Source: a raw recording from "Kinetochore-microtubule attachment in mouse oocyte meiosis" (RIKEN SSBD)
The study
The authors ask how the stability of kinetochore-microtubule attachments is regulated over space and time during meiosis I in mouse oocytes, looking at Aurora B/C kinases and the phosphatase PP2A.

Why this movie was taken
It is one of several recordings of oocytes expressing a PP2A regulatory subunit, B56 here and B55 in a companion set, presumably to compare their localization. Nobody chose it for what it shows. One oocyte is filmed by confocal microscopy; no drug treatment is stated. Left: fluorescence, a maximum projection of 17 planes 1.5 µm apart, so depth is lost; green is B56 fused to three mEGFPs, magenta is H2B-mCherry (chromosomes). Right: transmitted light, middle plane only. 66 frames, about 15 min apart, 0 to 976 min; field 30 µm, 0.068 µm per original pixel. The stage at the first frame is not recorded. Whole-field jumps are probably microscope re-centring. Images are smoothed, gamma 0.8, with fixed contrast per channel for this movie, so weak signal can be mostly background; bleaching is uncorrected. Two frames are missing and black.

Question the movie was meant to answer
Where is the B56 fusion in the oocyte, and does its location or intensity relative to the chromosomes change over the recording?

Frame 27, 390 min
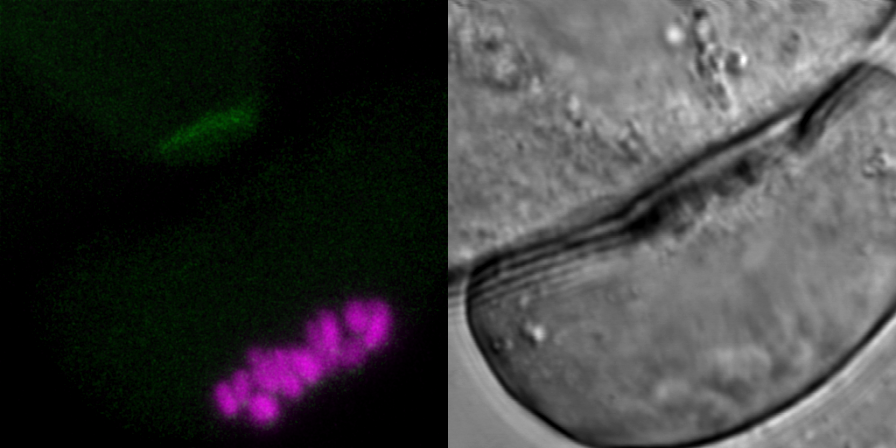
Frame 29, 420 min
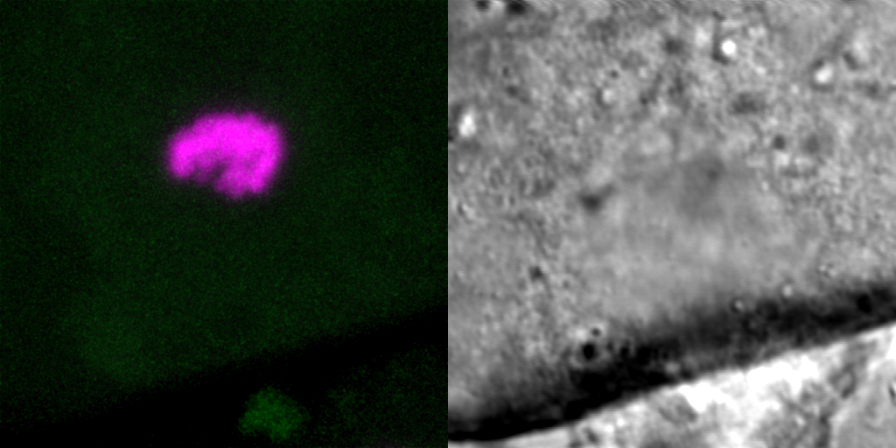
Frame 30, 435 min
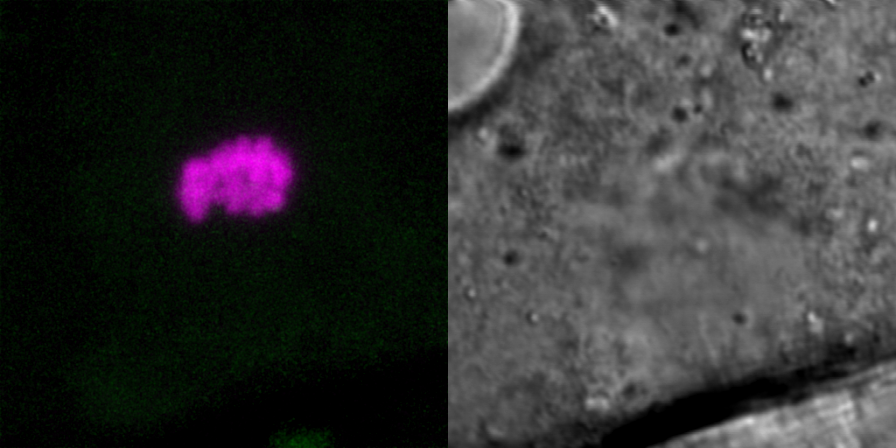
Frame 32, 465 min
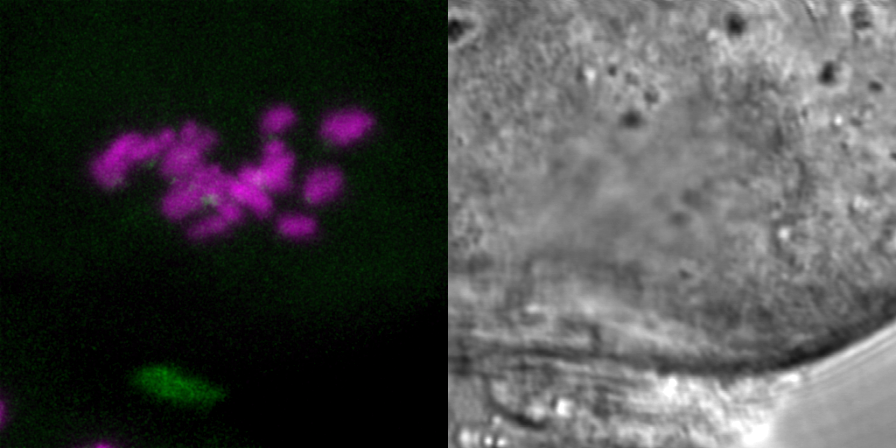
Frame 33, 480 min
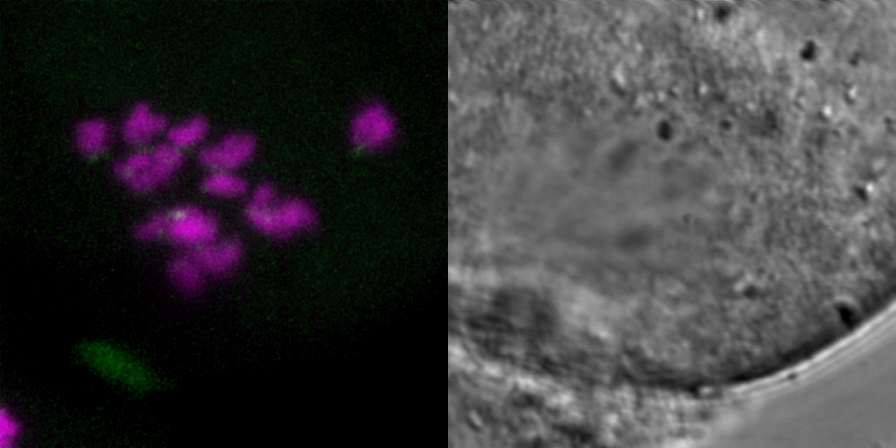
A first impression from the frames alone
B56 forms a midzone streak that condenses into a midbody-like body and crosses from the oocyte side to the polar-body side of the boundary. Frames: as the homologs part, a B56 streak about 7 µm long appears parallel to the departing chromosome row. It shortens to a compact body by 405-420 min and is the brightest B56 structure in the field while chromosomal B56 is lost. It lies just on the oocyte side of the transmitted-light boundary at 390 min and on the polar-body side from 405 min. Known: PP2A-B56 works with KIF4A at the anaphase central spindle in other cells. Inference: B56 moves from chromosomes to midzone at anaphase and is captured in the meiotic midbody, perhaps acting in polar body cytokinesis. The change of side could mean that the midbody is handed to the polar body. This was outside the question asked. Summary comparison: compact off-chromosome B56 bodies also appear around division in three other B56 oocytes.

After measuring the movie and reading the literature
PP2A-B56 gathers where the polar body separates
In four of four mouse egg cells filmed, a fluorescent phosphatase subunit formed a bright body away from the chromosomes around the time the polar body was formed, most likely at the division structure called the midbody, where a close relative is already known in cultured human cells.

No microtubule or midbody marker, tag-only control or 3D stack exists in these files, so the body's identity is inferred.

As a mouse oocyte divides its homologous chromosomes and pinches off a polar body, the central spindle is squeezed into a midbody. At 390 min this movie shows a B56 bar 6-7 µm long and 1 µm wide, seven times brighter than cytoplasm and free of the chromosome colour. It was absent 15 min earlier, with the homologs about 9 µm apart. As it appears, B56 over the chromosomes falls to less than half its metaphase level, then recovers in meiosis II. The first reader saw a real event.

Three details change. The bar shortens once, possibly by tilting, and then stays about 4.6-4.9 µm. It is the brightest B56 object only until kinetochores refill. The crossing to the polar body is not shown: after 390 min the bar lies in the dark gap between the cells.

A body away from chromosomes around division occurs in 4 of 4 B56 oocytes, but the early bar in only 2 of 4. One oocyte shows no body for four frames after anaphase; another divides abnormally, its chromosome sets rejoining. Two B55 oocytes show no peak on the axis between the sets, in one frame each. That control is weak: the sets are 19-22 µm apart, against 29 µm in the first B56 frame showing both sets and the bar, and one B55 oocyte has a diffuse off-axis green band at the mid-plane. B56 specificity is therefore suggested, not shown.

Projection cannot easily create a bright, sharp bar that was absent a frame earlier, but it can alter its apparent length, its shape (disc or ring) and which side of the boundary it seems to be on. Fixed contrast and gamma change ratios, and green saturates in one oocyte (L6). Sampling every 15 min hides the order of events.

I put midzone or midbody at about 85%. A ring pool, a tag effect and an inclusion remain rivals. Movement of the same molecules from kinetochores, a role in cytokinesis and inheritance by the polar body are untested.

The nearest paper opened shows a B56 subunit at the HeLa midbody, with PP2A-B' recruited through centralspindlin. The oocyte midbody itself is well described. Oocyte reviews place B56 at kinetochores and centromeres in the passages found. The source paper could not be read; its abstract concerns kinetochores. What is left as new is the live view in mouse oocytes: an expected relocation, of moderate interest.

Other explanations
1) 3mEGFP or overexpressed fusion trapped at the midbody regardless of B56, about 8%. Against: on-axis profiles in B55 with the same tag show no peak (L9 frame 33: 20-30; L4 frame 37: fall from about 80 to 5). For: those frames may be too early, later B55 midbodies were not located, L9 frame 33 has a diffuse off-axis band at the mid-plane (maximum 191 against cytoplasm 46), and 3mEGFP alone was not filmed. A similar off-axis maximum was present in L9 at metaphase (frame 32), which favours trapped cytoplasm.
2) Cortical or contractile-ring pool, about 8%. For: at frame 27 the bar hugs the oocyte rim; L22 frame 35 looks hollow; L6 frame 24 is in pieces, as a ring seen in projection could be. Against: a compact bar lasts two hours between the cells in L23.
3) Inclusion or aggregate, about 6%. For: bright and long-lived; L21 appears late. Against: first seen around division in 4 of 4.
4) Bleed-through, debris or splice, about 1%. Red in the body is 0-5 in L23. It is 15-18 in L6 frames 31-33, where green is saturated, 11-13 in L21 frame 32, and 47 in L22 frame 37, where chromosomes overlap; most bodies have little red.
5) For the change of side only: rotation, projection and a one-plane boundary, about 85%, rather than handover.

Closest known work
Nearest: PMC5586252 (opened). In HeLa cells PP2A catalytic, scaffold and B'γ1 (B56γ) subunits lie at the midbody dark zone and bulge like Cyk4; Plk1 phosphorylation of Cyk4 recruits PP2A-B'. Same: a B56 subunit at the midbody. Left as new: live mouse oocyte meiosis I, its timing against kinetochore loss, and persistence for two hours (1 oocyte measured over that time).
PMC7108865 (opened): KIF4A-B56 binding; cites Bastos et al. 2014 (not opened) for the anaphase central spindle. Human mitosis.
PMC10654508 (opened): mouse oocyte midbody with PRC1 discs, MKLP1 ring and cap, arms persisting to metaphase II. Same structure; the passages found contain no PP2A result.
PMC7072534 (opened): review of PP2A-B56 in mouse oocytes; passages found cover kinetochore and centromere, no midzone pool.
PMC12357305 (opened): review; B56 may be redirected from BubR1 to KIF4A at anaphase; oocyte passages cover centromere and kinetochore.
PMC5432312 (opened): B55α in mouse oocytes is diffuse after germinal vesicle breakdown.
PMC6398977 (opened): passages found gave no midbody data.
PMC6778137 (opened): says PP2A was previously implicated in cytokinesis.
PMC5171826, PMC4652202, PMC10979585 (abstracts only): other proteins move to the oocyte midbody at telophase I.

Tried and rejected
- One threshold for all frames missed frames 28 and 29; replaced by half-maximum segmentation around hand-seeded positions.
- Maximum-over-cytoplasm ratio as a B55 control: fails, because B55 (up to 4.2) overlaps B56 (2.3-16). On-axis profiles detect the B56 bar (124 against about 28 in L23 frame 27; 372-381 against about 117 in L6 frame 24, at the image edge) and find no peak in B55, but the B55 frames are not stage-matched and the profile misses L9's off-axis band.
- Progressive condensation: not supported after frame 29.
- Handover to the polar body: not supported.
- L22 not used for inheritance or normal timing: its sets rejoin at frames 36-38.
- My earlier statement that the body is midway between the sets was wrong (18.5 against 10.3 µm).
- B55 L12 and L13 were not opened (limit reached); later B55 frames were not searched for a midbody in the intercellular gap.

